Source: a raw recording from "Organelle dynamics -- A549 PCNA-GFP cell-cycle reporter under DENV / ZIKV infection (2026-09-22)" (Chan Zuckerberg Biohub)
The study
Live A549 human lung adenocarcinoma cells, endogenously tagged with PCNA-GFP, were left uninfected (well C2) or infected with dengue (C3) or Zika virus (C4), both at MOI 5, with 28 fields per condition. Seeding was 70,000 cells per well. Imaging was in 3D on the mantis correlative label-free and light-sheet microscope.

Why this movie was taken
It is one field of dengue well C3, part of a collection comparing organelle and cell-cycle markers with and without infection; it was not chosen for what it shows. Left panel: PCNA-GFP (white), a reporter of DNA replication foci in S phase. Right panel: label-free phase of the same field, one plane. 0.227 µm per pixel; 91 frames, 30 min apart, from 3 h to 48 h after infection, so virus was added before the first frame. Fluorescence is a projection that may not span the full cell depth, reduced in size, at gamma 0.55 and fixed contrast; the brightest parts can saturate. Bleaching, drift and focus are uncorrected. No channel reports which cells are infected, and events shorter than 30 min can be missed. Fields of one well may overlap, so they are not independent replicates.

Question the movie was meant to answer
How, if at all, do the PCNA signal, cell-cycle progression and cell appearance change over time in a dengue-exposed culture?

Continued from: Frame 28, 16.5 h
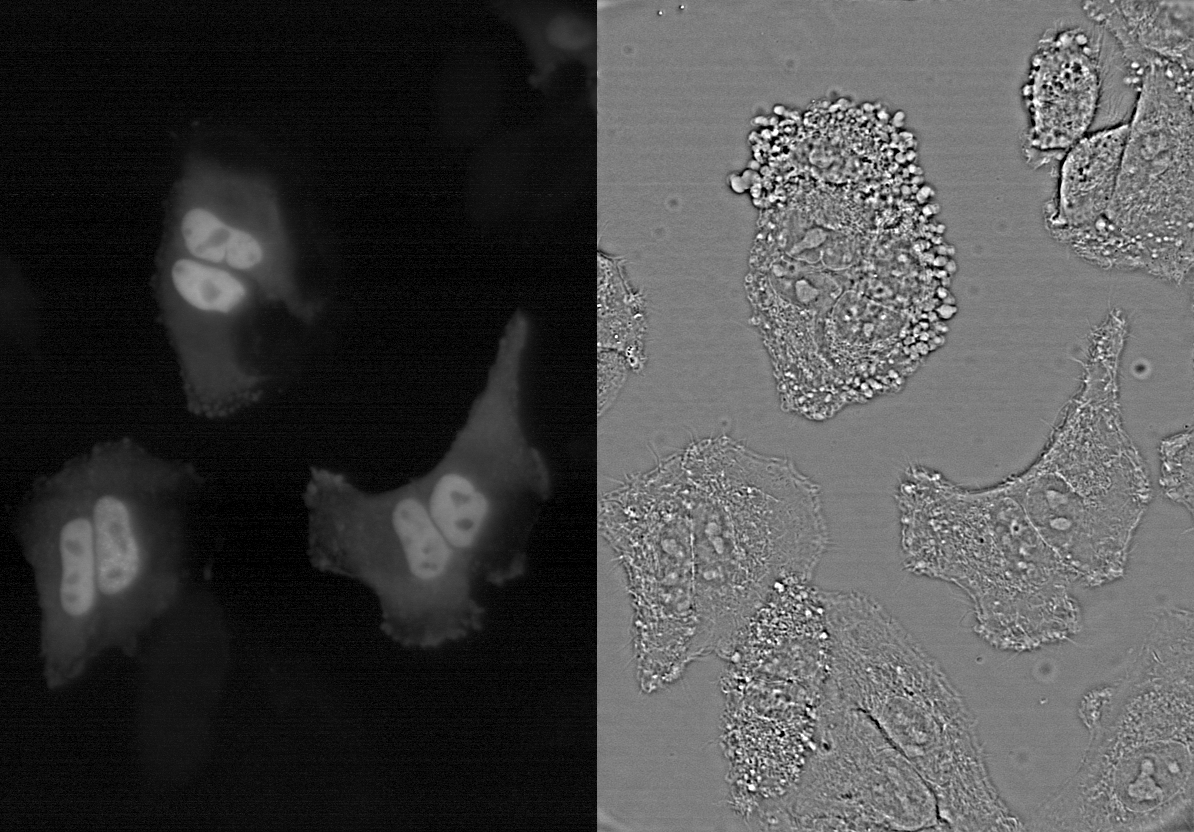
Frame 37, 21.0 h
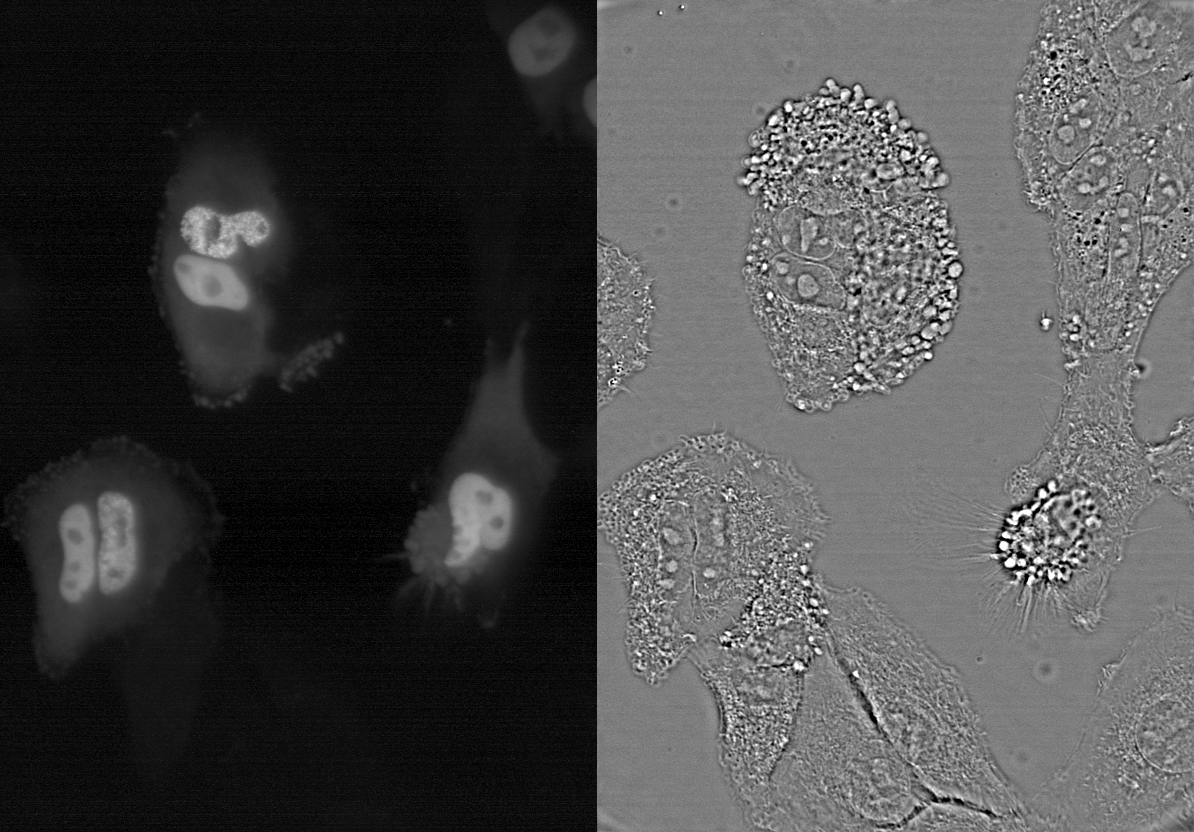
One daughter of the right pair has abruptly collapsed and is probably beginning to die. Still spread at 20.5 h, by 21.0 h it is a blebbing ball on retraction fibres. Unlike the earlier mitotic cells, it has kept PCNA in its nucleus, which is crumpled and indented, and no S phase was seen since its birth. This favours apoptosis-like contraction over mitosis, although recovery remains possible. Dengue could contribute at this time, but its infection status is unknown and its sister stays spread.

Replication continues elsewhere. Strong foci at 17.0 h confirm S phase in the left daughter; they weaken within the next hour, but by 21.0 h some still line its nuclear edge and nucleoli. The lobed upper nucleus is smooth at 18.0 h and filled with coarse, bright clusters at 18.5 h, after about 11.5 h in G1, so its shape does not prevent replication. Its partner remains diffuse; because nuclei sharing cytoplasm usually start S together, a binucleate cell is now less likely still.

The vacuolated cell's daughters have respread. Beside them another PCNA-dim cell rounds at 17.5 h and is flat again by 18.5 h, probably after dividing.

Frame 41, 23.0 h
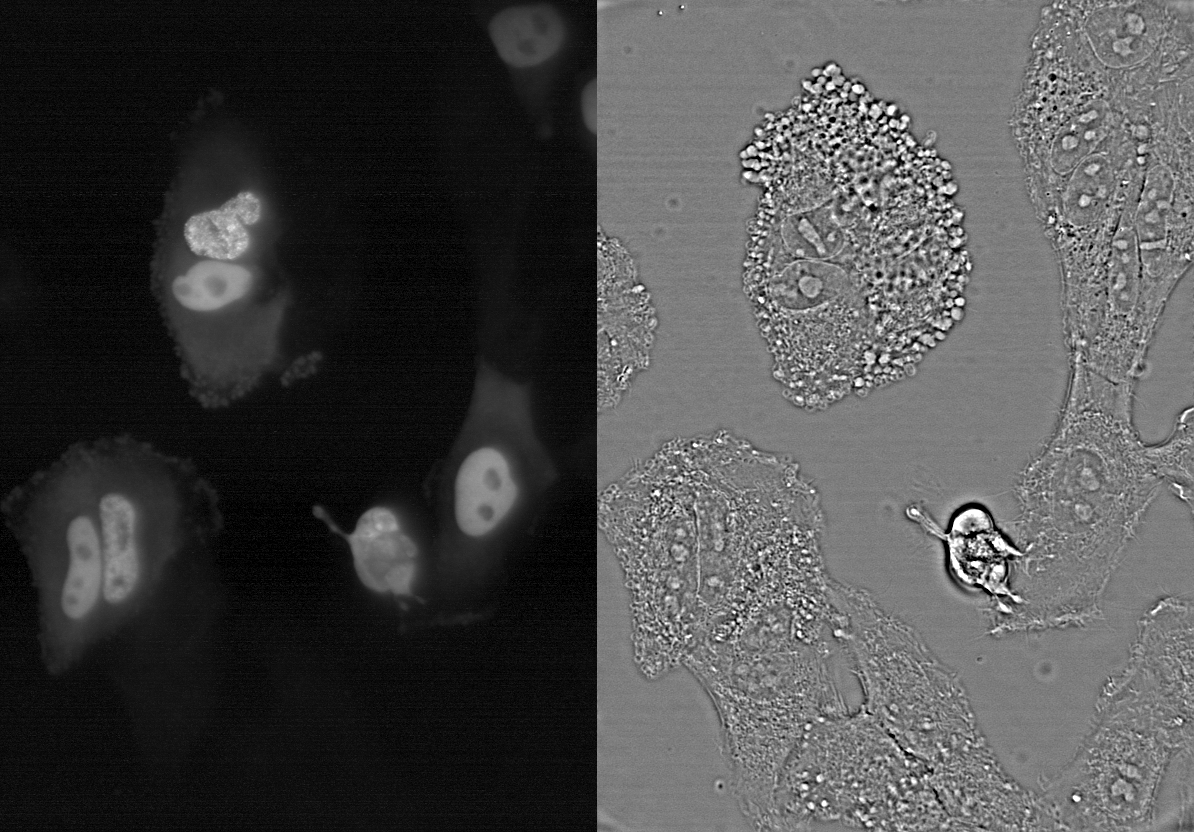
The collapsed daughter did not recover and is now dying in an apoptosis-like way. Its PCNA-filled nucleus compacts into a small, lobed body by 22.0 h and a bright, rounded mass with a dark recess by 22.5 h, while the cytoplasm blebs. By 23.0 h the cell is a shrunken, refractile remnant with PCNA spread through most of it, suggesting that the nuclear barrier has failed. Retained PCNA suggests that its plasma membrane is not yet fully leaky. Its sister remains spread with a smooth, intact nucleus, so death is not pair-wide; dengue's role remains unknown.

Below, neighbouring PCNA-dim cells continue dividing. One shows a probable metaphase plate at 21.5 h and two daughters by 22.0 h; another rounds at 22.0 h and divides by 22.5 h. Most have respread by 23.0 h.

In the lobed nucleus the coarse clusters of S-phase entry have broken up into a finer mesh of foci that fills the nucleus, consistent with moving from early towards mid-S. The left daughter still carries weaker foci, while both partners remain without any.

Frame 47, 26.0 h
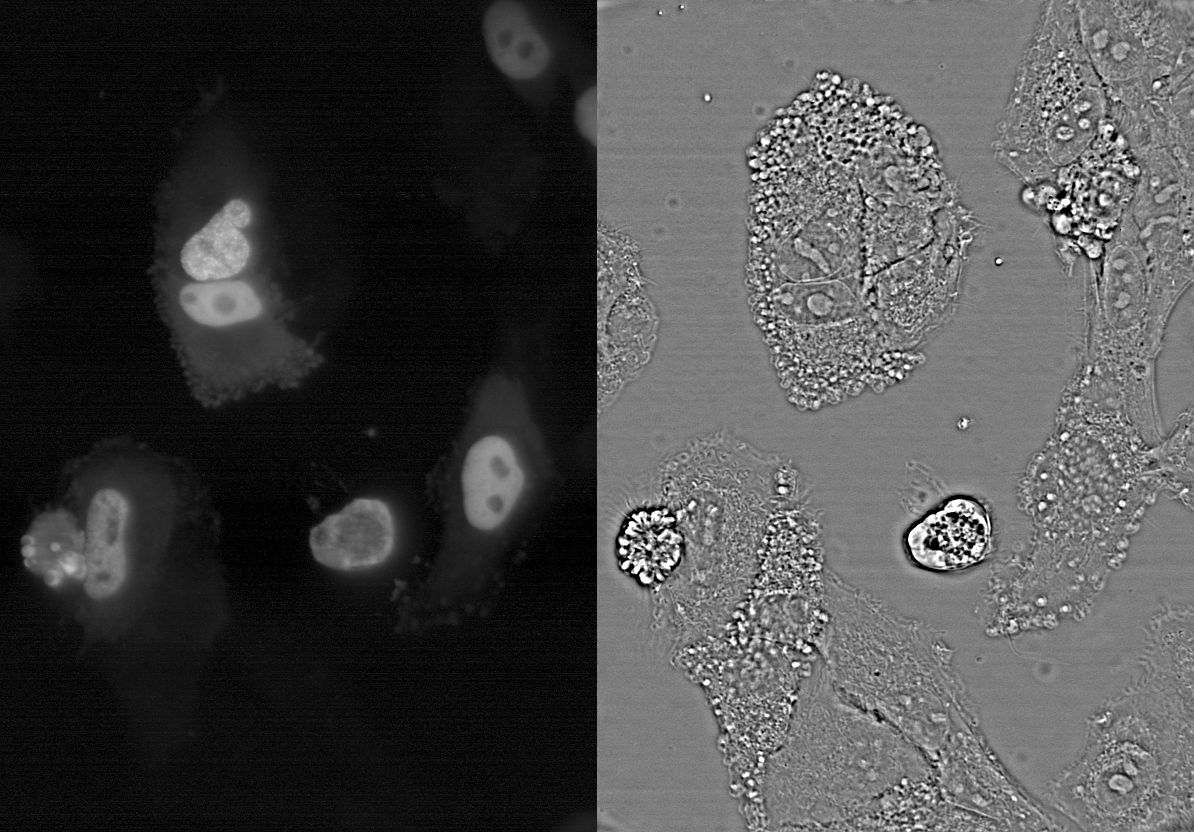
A second tagged cell is now dying, this time the left daughter that never showed replication foci. Its nucleus is smooth and intact at 24.5 h. By 25.0 h the cell is retracting and blebbing around a buckled nucleus, by 25.5 h PCNA lies in bright globules, and by 26.0 h only a compact cluster of blebs remains. Such rapid contraction and breakup resembles apoptosis, with probable nuclear fragmentation. Its replicating sister stays spread, with foci around its nucleoli, so the two were separate cells.

Both dead tagged cells collapsed without visible S-phase entry, roughly 10 and 16–17 h after birth. Dengue-induced stress is one possible cause, but two cells cannot establish a G1 link. The first corpse has rounded and lost its tethers yet retains PCNA, so it is not fully permeabilised.

In the upper-right group, a PCNA-dim cell abruptly contracts into blebs at 26.0 h, perhaps starting to die. Beside the upper pair, blebbing subsides and cell boundaries emerge; the lobed nucleus still replicates while its partner remains diffuse.

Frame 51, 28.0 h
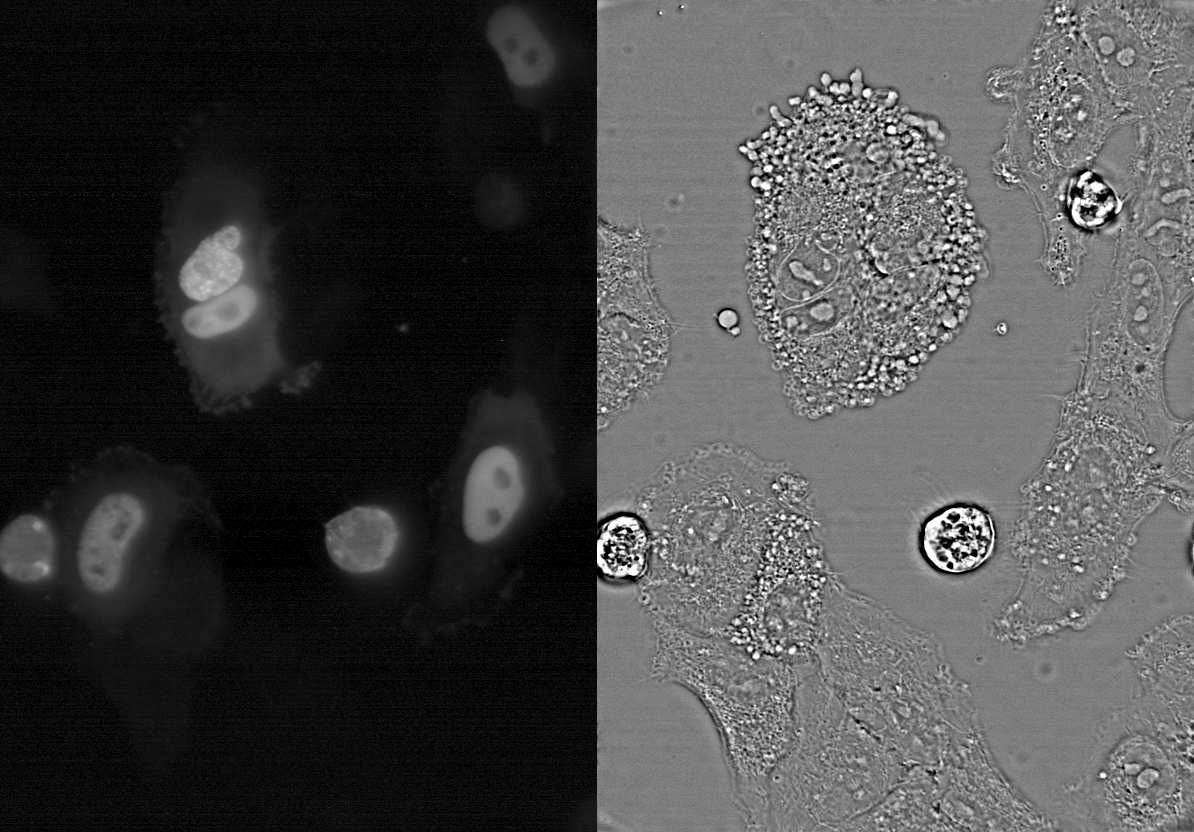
The PCNA-dim cell in the upper-right group is now probably dying as well: it tightens into a ball of blebs by 26.5 h and is a small, refractile sphere by 28.0 h, leaving its neighbours spread. Death is therefore not confined to tagged cells, though its link to dengue remains unknown.

The second tagged corpse stops blebbing between 27.0 and 27.5 h and becomes a smooth sphere holding diffuse PCNA and a few bright globules. In other apoptotic cells, caspase-activated ROCK drives actomyosin blebbing, so that contractile phase has probably run down here. The first corpse changes shape and rounds further; both still retain PCNA, so neither has clearly ruptured.

Among survivors, the lobed nucleus is losing its foci: the fine mesh of 23–25.5 h fades from 26.0 h to a faint mottle by 28.0 h. It has not passed through the larger, brighter foci that normally mark the end of S [PMC5464964], so fork activity may be declining rather than finishing. The left daughter is also only weakly mottled, while the upper partner and the right survivor remain smooth about 21 and 17.5 h after birth, consistent with prolonged G1. Beside the upper pair, strong blebbing returns, so the calming at 26.0 h was temporary.

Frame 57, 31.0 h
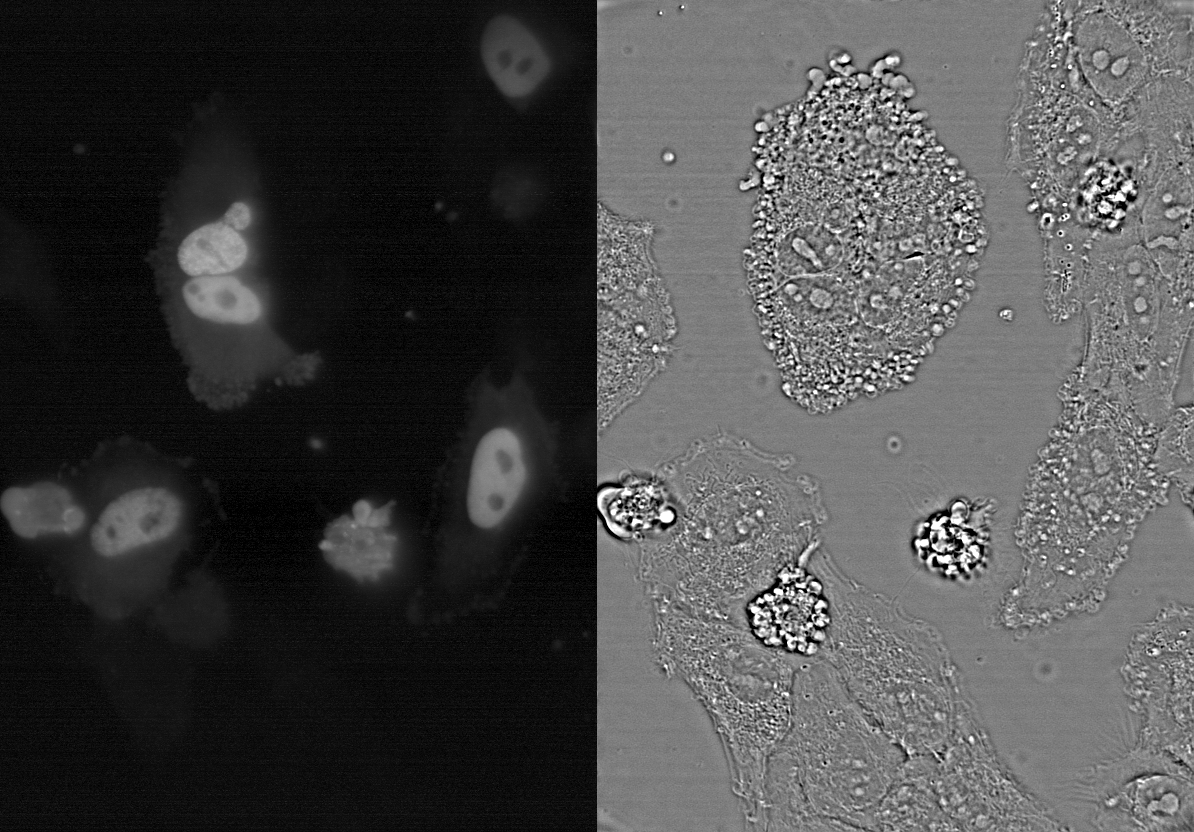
A fourth cell is probably dying: the heavily blebbed, PCNA-dim cell beneath the left survivor is still spread at 30.0 h, collapses by 30.5 h and is a tight ball of blebs at 31.0 h. Earlier mitotic cells made smoother spheres, so apoptosis-like contraction is likelier, though division is not yet excluded.

The existing corpses are changing again. The first tagged one pushes out a lobe at 29.0 h and is covered in knobs by 30.5–31.0 h; the second elongates and bulges, and the PCNA-dim corpse becomes knobbly too. Blebbing in the second had therefore paused rather than run down, as I suggested at 28.0 h. Renewed contraction or late fragmentation could explain this. Both tagged corpses still retain PCNA.

The lobed nucleus keeps only a faint mottle, and its small lobe now joins by a narrow neck. It entered S about 12.5 h ago; uninfected daughters in the same collection take about 15 h to complete S, so its duration is not yet abnormal. What is unusual is that its foci have faded instead of enlarging. The left survivor is equally faint, so active replication cannot be told from stalled forks or G2. Both smooth nuclei remain without foci.

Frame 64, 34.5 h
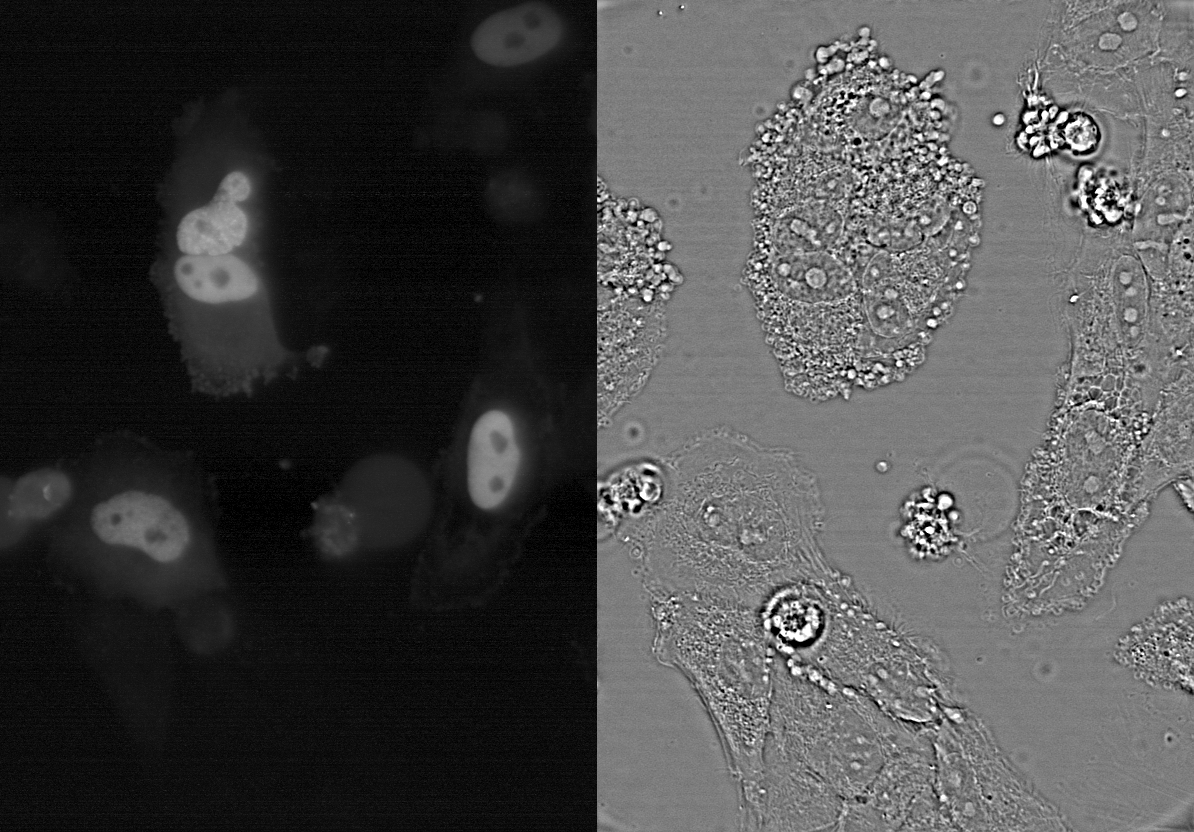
The first tagged corpse is now failing as a sealed, contractile body. It is knobby and PCNA-rich through 33.0 h, but by 33.5 h it has inflated a large, smooth balloon beside a smaller, dimmer remnant. About half of its total PCNA signal disappears in that same 30 min, so the membrane probably leaked as the balloon formed. The diffuse clamp left inside the balloon then thins as it keeps swelling to 34.5 h, while the total holds nearly steady. Osmotic swelling of membrane detached from the cortex, as in secondary necrosis, fits best; partial retention suggests that the breach was brief or incomplete.

The PCNA-dim cell beneath the left survivor becomes a smooth sphere by 32.0 h but never divides, making death much likelier than mitosis. A fifth cell, in the upper-right group, collapses into blebs by 31.5 h and stays a compact cluster, itself ballooning on one side by 33.5 h, so it too is probably dying. Deaths are accumulating, but their dependence on dengue cannot be judged from this field.

The lobed nucleus and the left survivor's stay faintly mottled, with no sign of the large late-S foci. Both smooth nuclei still lack foci.

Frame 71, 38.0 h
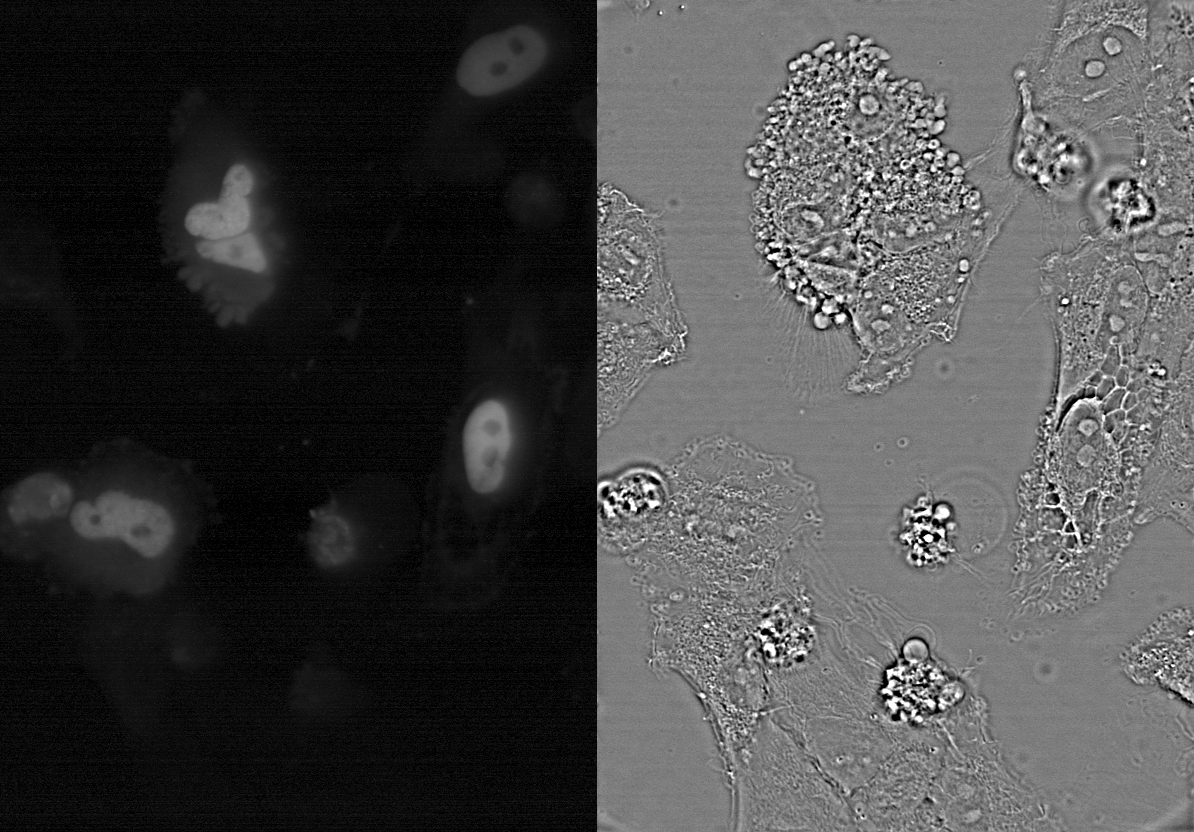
The upper tagged partner is now probably dying, after about 31 h without visible S-phase entry. Its nucleus is smooth and oval through 37.5 h; by 38.0 h it is crumpled into a triangle but still holds PCNA, while the cytoplasm contracts into blebs and leaves retraction fibres. This matches how the earlier tagged deaths began. All three tagged cells that collapsed had shown no foci, whereas both tagged cells seen entering S survive. But the right survivor and a tagged cell at the upper margin also lack foci and live, so the pattern is weak.

A PCNA-dim cell in the lower group also collapsed into blebs by 35.0 h. Its older neighbouring corpse lost its smooth, refractile rim by 37.5 h, probably through lysis. The first corpse's balloon goes on dimming and is almost empty of PCNA by 37.5 h though its outline persists, so its membrane has become leaky; the remnant keeps some, perhaps trapped, clamp.

The right survivor develops large perinuclear vacuoles, packed into a honeycomb by 35.5 h, which exclude PCNA and press on its nucleus. They could be swollen ER or endosomes, from infection or other stress.

